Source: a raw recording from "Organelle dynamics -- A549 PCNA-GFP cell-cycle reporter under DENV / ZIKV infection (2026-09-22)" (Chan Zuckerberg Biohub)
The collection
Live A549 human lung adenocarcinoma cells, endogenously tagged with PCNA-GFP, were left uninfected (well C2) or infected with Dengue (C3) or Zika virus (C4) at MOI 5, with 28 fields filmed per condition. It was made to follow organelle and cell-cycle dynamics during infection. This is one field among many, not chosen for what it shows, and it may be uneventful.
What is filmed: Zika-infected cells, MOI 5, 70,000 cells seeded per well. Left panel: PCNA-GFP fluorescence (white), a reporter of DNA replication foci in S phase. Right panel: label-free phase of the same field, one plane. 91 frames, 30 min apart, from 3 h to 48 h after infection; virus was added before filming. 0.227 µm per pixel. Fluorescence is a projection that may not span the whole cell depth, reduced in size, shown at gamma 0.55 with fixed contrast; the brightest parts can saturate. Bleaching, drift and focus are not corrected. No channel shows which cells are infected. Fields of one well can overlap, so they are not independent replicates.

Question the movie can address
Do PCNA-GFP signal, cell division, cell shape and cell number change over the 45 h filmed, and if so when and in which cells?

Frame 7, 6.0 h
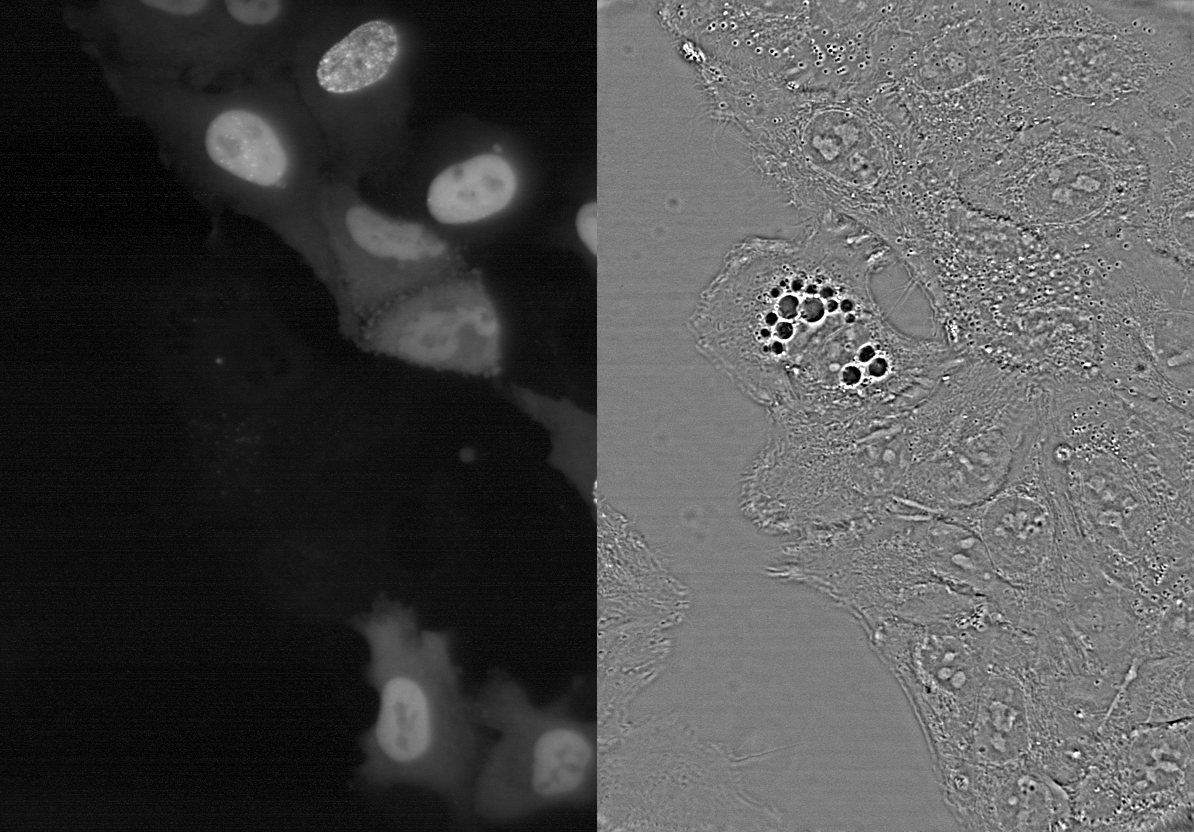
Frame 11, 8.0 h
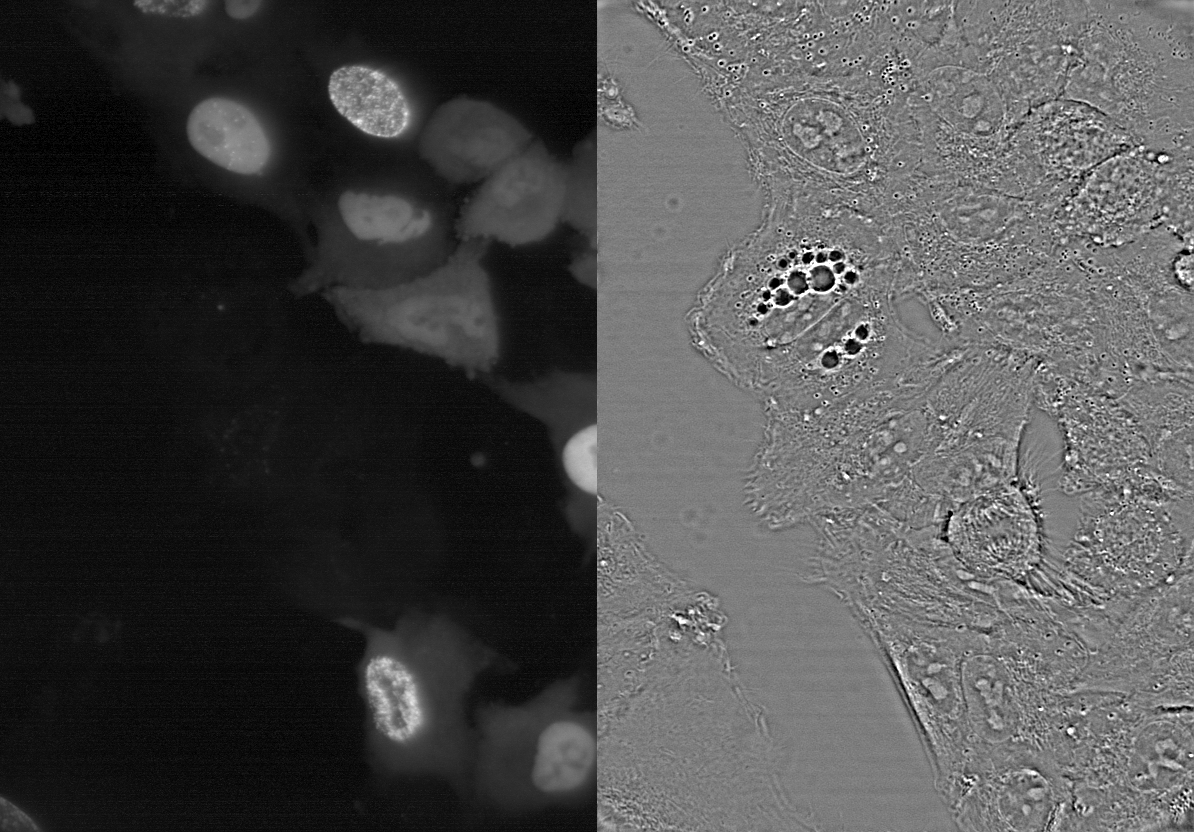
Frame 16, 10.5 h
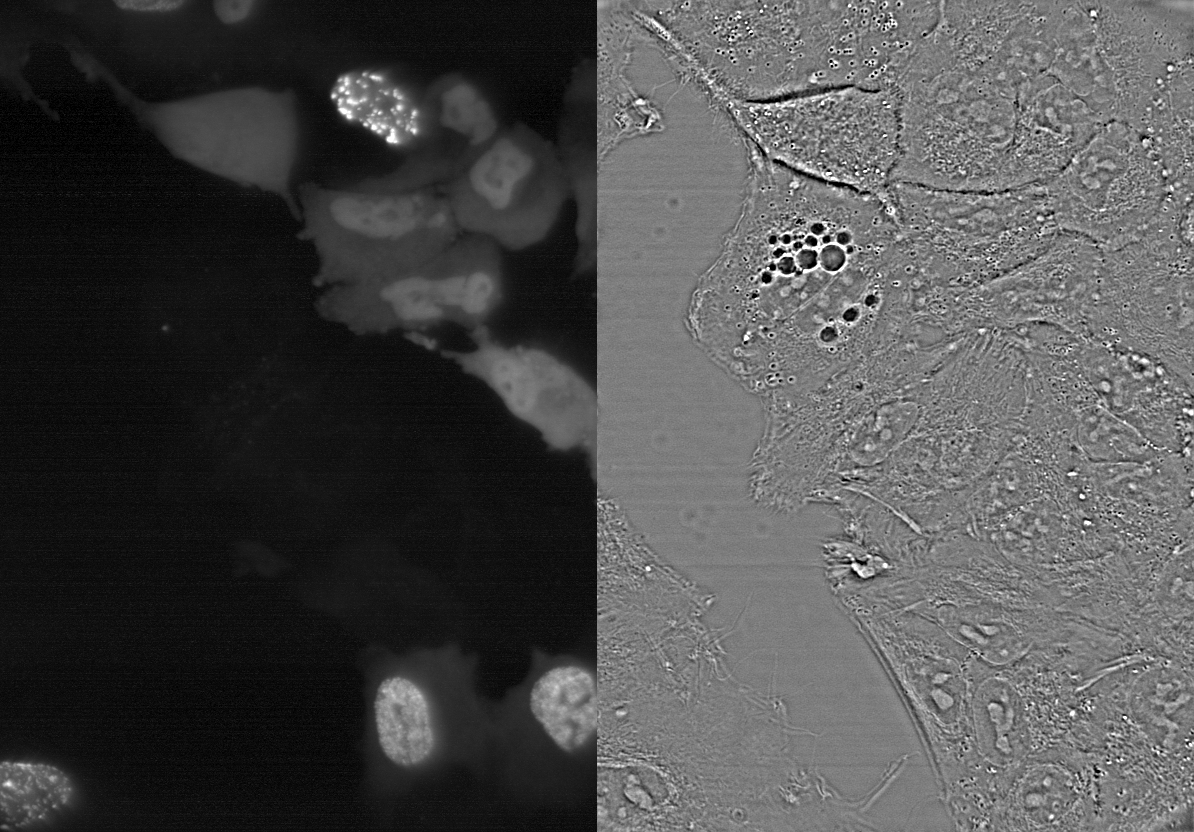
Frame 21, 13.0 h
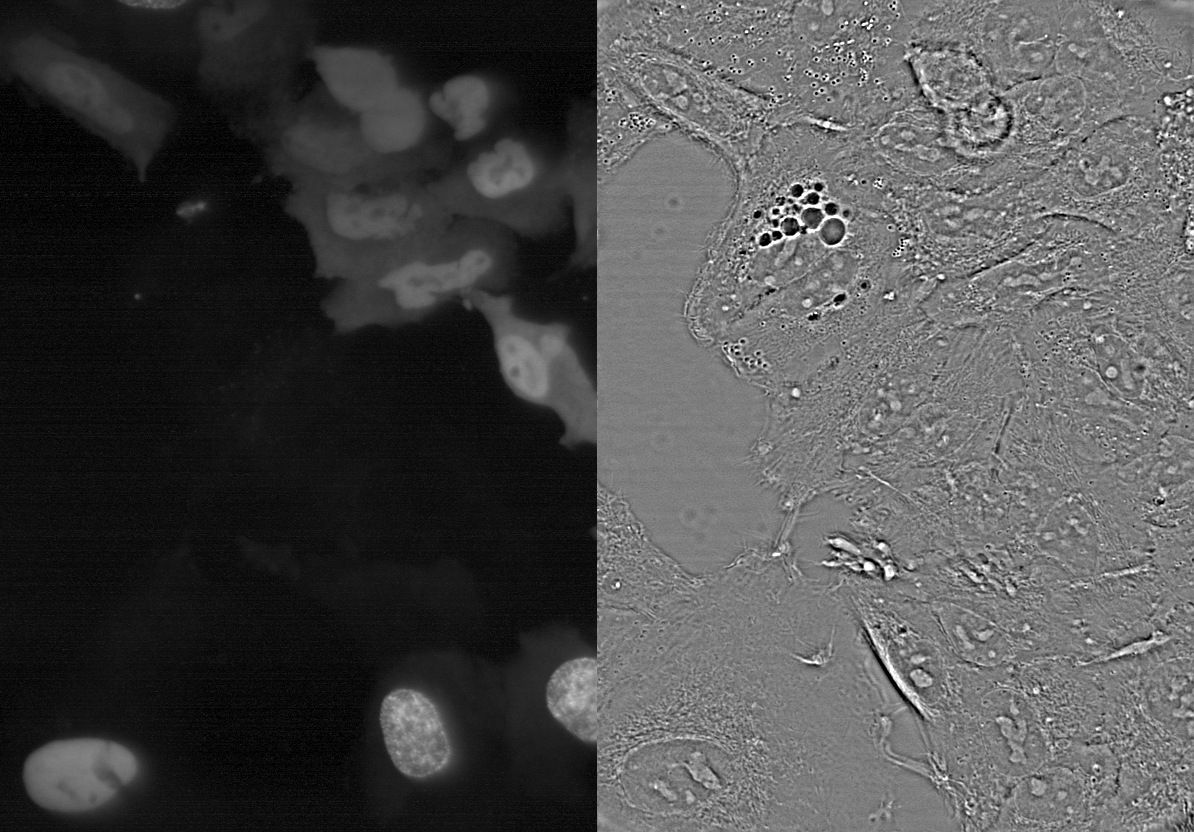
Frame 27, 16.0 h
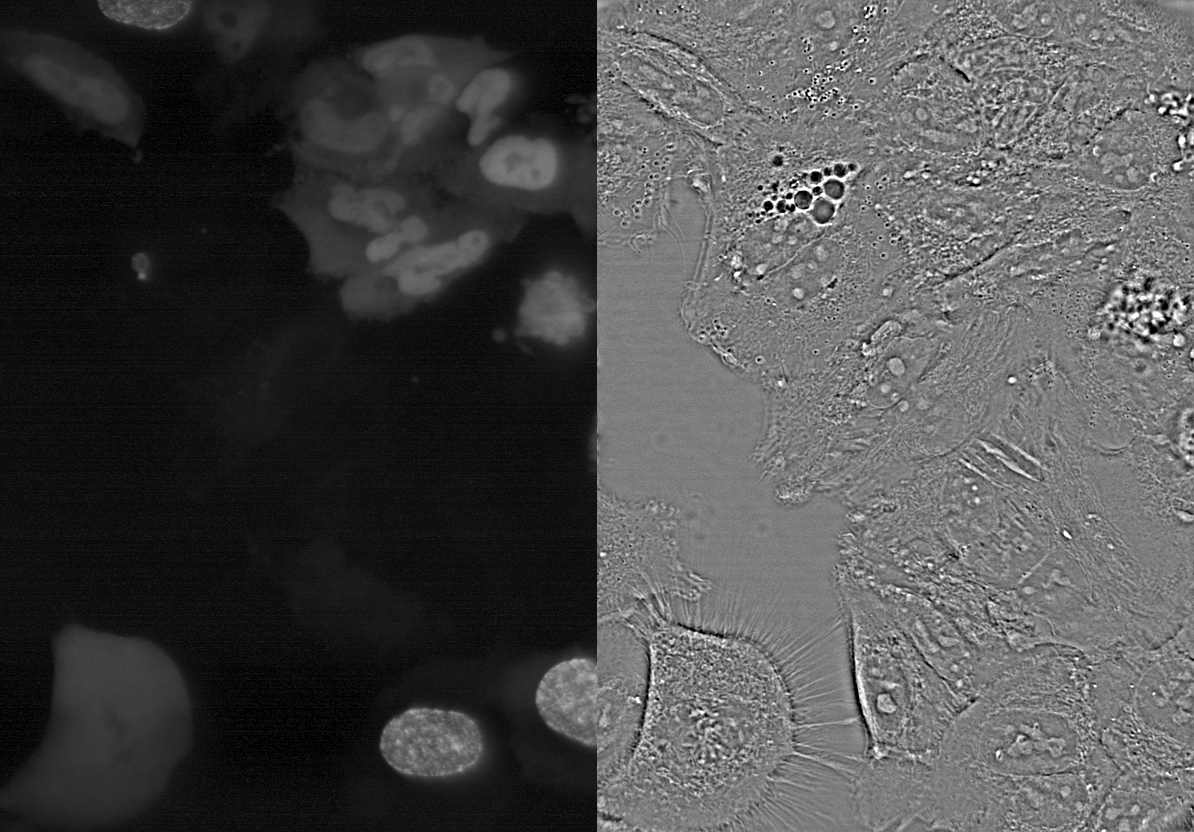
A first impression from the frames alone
Several cells enter mitosis almost as soon as replication foci vanish, and some of their progeny arrest or die. The right-hand nucleus of the first S-phase pair still has several foci at 5.5 h, is diffuse at 6.0 h, loses nucleolar shadows at 6.5 h and is two daughters by 7.0 h, so visible G2 is at most about 1-1.5 h. The upper late-S nucleus goes from foci to rounding in about 2 h, and one lower partner from 19.5 h to 20.5 h. A neighbour that finished at about 5 h waits until 10.5 h. Of the 7.0 h daughters, one takes about 12 h to reach S, replicates slowly and dies, and the other shows no S phase in 41 h. Both daughters of the second case die in about 5 h, and the surviving lower daughters never show foci. Premature mitosis with under-replicated DNA is known to cause G1 arrest in daughters, so a weak G2 checkpoint could link these fates. This is inference: longer-G2 cells also produced a dying daughter, and faint final foci may be invisible.

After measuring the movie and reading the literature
Quick entry into division also occurs without virus
Some cells in this Zika-exposed field start dividing within 1.5 to 2 hours of their last visible DNA-copying spots, but one of 28 uninfected cells was just as quick and both its daughters went on to copy their DNA and divide, and quick division did not mark out the Zika-well daughters that stalled or died.

Two tests the first reader's interpretation needs came out against it. Short G2 is not absent from uninfected cells, and within the Zika well daughter fate does not follow mother G2. Tests of mechanism (damage markers, infection status, rescue) cannot be run here.

The timing observation itself is right. The right-hand nucleus has late foci at 5.5 h, is diffuse at 6.0 h, loses nucleolar shadows at 6.5 h and is two cells at 7.0 h; texture drops from 0.174 to 0.043 in one frame. The upper cell takes 2.0 h from last foci to envelope loss, the lower cells 1.5 and 2.0 h, the left neighbour 6.0 h. In all, 4 of 8 cells in this field take 2.0 h or less. The delayed daughter is not clearly slow: its S lasted at least 13.5 h, against about 14-16 h in controls.

In three uninfected fields, 28 exits have a median of 3.5 h, range 1.5-5.5 h, with 2 of 28 at 2.0 h or less. One control mother took 1.5 h, and both its daughters entered S and reached mitosis. One lineage shows that a short G2 is not sufficient for failure; it does not give a rate.

Within the Zika well, deaths were 5 of 9 daughters of short-G2 mothers and 3 of 5 of longer-G2 mothers (P=1). Numbers are small and a weak link remains possible. The 6.0 h mother's daughters both appear to die at about f48-50, whereas the lower cells' daughters survive.

The larger difference lies between the wells: 1 of 19 followed daughters in the Zika fields entered S, against 14 of 16 in controls; by mother 1/10 against 8/8, P=0.0004 (scored by eye). Infection is a plausible cause but is inferred, with one well per condition and no infection marker. Nuclei not born on film still entered S in the Zika well.

A modest G2 shortening is open: 12 Zika exits, median 2.5 h, P=0.051, but P=0.36 without the three named cells. The projection could miss faint last foci, and 30 min sampling blurs each value by about half an hour; both act on control and Zika wells alike. Only six of the 84 fields were read, and this one was selected for short cases.

No paper accompanies the data. The nearest opened paper, PMC6423720, finds G2 variable and uncoupled from daughter G1. PMC5364389 agrees. PMC9093132 reports unscheduled mitosis in Zika-infected progenitors. What is left as new is the A549 daughter record, a count only.

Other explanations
1. Weak G2 checkpoint, under-replicated mitosis, daughters arrest or die (first reader). For: shorter-interval trend; unscheduled mitotic entry in Zika-infected neural progenitors (PMC9093132); 5/9 short-G2 daughters die. Against: control counterexample 2/2 daughters cycling; 3/5 long-G2 daughters also die (P=1); no damage marker. Small numbers leave it about 12%.

2. Real modest G2 shortening in the Zika well without effect on fate. For: P=0.051, all 3 field medians below controls. Against: P=0.36 without the three named cells; one well, selected field, unblinded. About 25%; compatible with the best explanation.

3. Detection artefact. Faint foci outside the projected depth or hidden by gamma and fixed contrast could make the last focus seem too early, which would make true G2 still shorter; 30 min sampling alone gives +/- 0.5 h. It acts on both wells and cannot remove the control counterexample. About 10% as a main cause of the well difference.

4. Light, crowding or well effects arrest daughters. For: one well each; some control nuclei show no foci for many hours (C2_0008) and one C2_0047 cell never divides after S ends at f24. Against: 14/16 control daughters cycle under the same imaging. About 10%.

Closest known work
NEAREST: PMC6423720 (opened): PCNA live imaging in RPE, U2OS and H9; G2 highly variable and uncoupled from other phases, including mother G2 and daughter G1 after DNA damage. Same measurement; no virus, no A549.

PMC5364389 (opened): RPE1 with PCNA and p21-GFP; damage from S phase gives p53/p21-dependent daughter G1 arrest in one or both sisters, and mother G2 length is not predictive of daughter G1. No virus.

PMC9093132 (opened): Zika in human neural progenitors, unscheduled mitotic entry with DNA damage, no Chk1/Chk2 activation, mitotic catastrophe. No per-cell G2 duration; gross abnormalities reported in progenitors and not in the other cell types.

PMC5464964 (opened): endogenous PCNA reporter, S/G2 boundary from intensity distribution width, as here.

PMC5133962 (abstract only): Zika, p53 and arrest in neural progenitors. PMC13288479 (abstract only): Zika in A549, aggresomes and UPR.

LEFT AS NEW: only the A549 per-cell record, mainly daughters not re-entering S in the Zika well (1/19 v 14/16); arrest in Zika-infected progenitors is already published.

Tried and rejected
Short G2 as the cause of daughter failure: not supported, with low power. Slow S in the delayed daughter: rejected, control S is 14-16 h. Focus-threshold artefact: 10 of 10 tracks unchanged. Saturation at most 0.0002 in sampled frames and no near-identical consecutive frames. Early-only controls (n=9, median 3.5 h) against the 11 Zika values then in hand: P=0.13. My earlier reading that a C4_0035 3.0 h mother had a daughter dying by f42 was withdrawn: the dying cell belongs to an older neighbouring pair. The earlier estimate of 1 of 18-20 daughters was replaced by the recount. Excluded as unscorable: right-edge main cell near f3, giant C4_0119 nucleus, late flickering or dying C4_0035 nuclei, edge daughters of C4_0119 f22 and C2_0008 f28. One C2_0047 cell that never divided after S ended at f24 is not in the 28 intervals.

